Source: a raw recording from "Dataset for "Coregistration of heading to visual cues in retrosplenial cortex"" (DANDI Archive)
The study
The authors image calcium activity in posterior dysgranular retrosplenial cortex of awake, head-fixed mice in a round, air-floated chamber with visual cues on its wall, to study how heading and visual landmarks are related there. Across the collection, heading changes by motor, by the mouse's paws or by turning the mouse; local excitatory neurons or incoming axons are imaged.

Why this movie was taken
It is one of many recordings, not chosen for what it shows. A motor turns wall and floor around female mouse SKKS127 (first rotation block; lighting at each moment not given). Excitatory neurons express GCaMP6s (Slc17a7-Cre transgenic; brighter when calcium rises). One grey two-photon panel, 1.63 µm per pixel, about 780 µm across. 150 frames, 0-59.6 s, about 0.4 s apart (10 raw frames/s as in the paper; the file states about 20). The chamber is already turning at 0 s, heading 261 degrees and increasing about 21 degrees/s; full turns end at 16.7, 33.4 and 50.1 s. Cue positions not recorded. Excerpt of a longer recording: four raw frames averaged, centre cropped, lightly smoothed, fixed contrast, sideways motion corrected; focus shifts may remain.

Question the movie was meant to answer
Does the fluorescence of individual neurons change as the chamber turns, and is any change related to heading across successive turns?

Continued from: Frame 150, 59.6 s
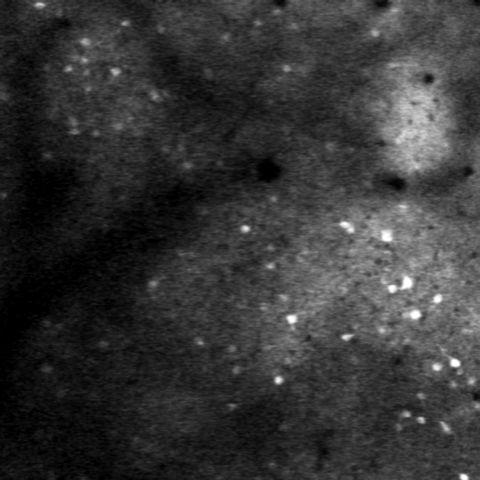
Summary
In posterior dysgranular retrosplenial cortex, excitatory neurons are known from other work to combine visual landmarks with heading signals (PMC6013279, PMC10932540). Firing admits calcium, and GCaMP6s brightens and then fades over a second or so, so this movie shows a slow, delayed trace of spiking. The mouse's head is fixed while the chamber turns, so landmarks, paws or internal estimates would have to carry any heading signal.

Over about three and a half turns, activity passed among scattered neurons rather than rising everywhere. In the first turn, a cell left of the bright cluster rose at 5.6 s and faded slowly, a shadow-side cell stood out at 7.6 s, and a touching pair above and left brightened by 16.0 s. Other cells burst near 16.4, 34.0-34.4, 38.8, 46.4, 50.0 and 58.4-58.8 s. Part of the cluster stayed bright throughout, but one of its lower cells faded from about 26 s, and its leftmost cell faded from 24 s, recovered within 0.4 s at 30.0 s and faded again after 55 s. Several normally bright neurons sank together to a low near 32.0 s and then recovered. Broad brightening at 12.8, 24.4, 40.0 and 57.2 s probably included depth shifts.

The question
The movie answers it partly. Individual neurons clearly change: close neighbours brighten and dim in opposite directions, as around 12.0 s, 17.6-20.4 s and 58.4-59.6 s, and single bursts decay smoothly, which focus alone cannot easily explain.

A relation to heading is not established. The clearest candidates recur but each misses a pass. A cell in the dim tissue well left of the cluster rose near 56-76 degrees at 7.6, 24.8 and 57.6 s but only weakly near 40-42 s. A small cell just above and left of the cluster burst near 254-259 degrees at 16.4 and 50.0 s but not near 33 s. An elongated cell below and left responded near 283-310 degrees at 18.0 and 34.4 s but not near 52 s. The pair above and left, active near 240-246 degrees, also brightened at many other headings. Many other predicted repeats failed, and successive responses just below the cluster came from different neurons. Among about 150 bright spots compared across turns, a few recurring this well is close to what chance would give. Three turns, slow indicator decay and depth shifts limit the test.

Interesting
1. Several neurons, including one well below and left of the cluster, are bright for most of the movie, yet that one fell to less than a third around 32 s together with others and partly returned within about a second. They may fire tonically and lose a shared drive briefly, or the imaging depth may have drifted. The shared dip is clear, its cause is not. Cell-attached recording, or a calcium-independent fluorophore imaged alongside, would separate these.

2. Touching neurons often respond at different times, as in the cluster and the pair just right of it. Neighbours may receive different inputs, so activity may be organised finely rather than in patches. I am fairly confident of the different timing, not of its cause. Pairwise correlations against distance, after removing neuropil signal, would test this.

3. Haze brightened near 43-76 degrees on all four passes (7.2-7.6, 24.4-24.8, 40.0, 57.2-57.6 s), with signs of depth change. The mouse may move or become aroused at one landmark, or the motor may tilt the chamber there. Confidence is low, because brightening came every few seconds at other headings too, and a recording from another mouse in the same collection shows similar episodes while its chamber is still. Paw and pupil video, a calcium-independent fluorophore and rotation in darkness could separate these.

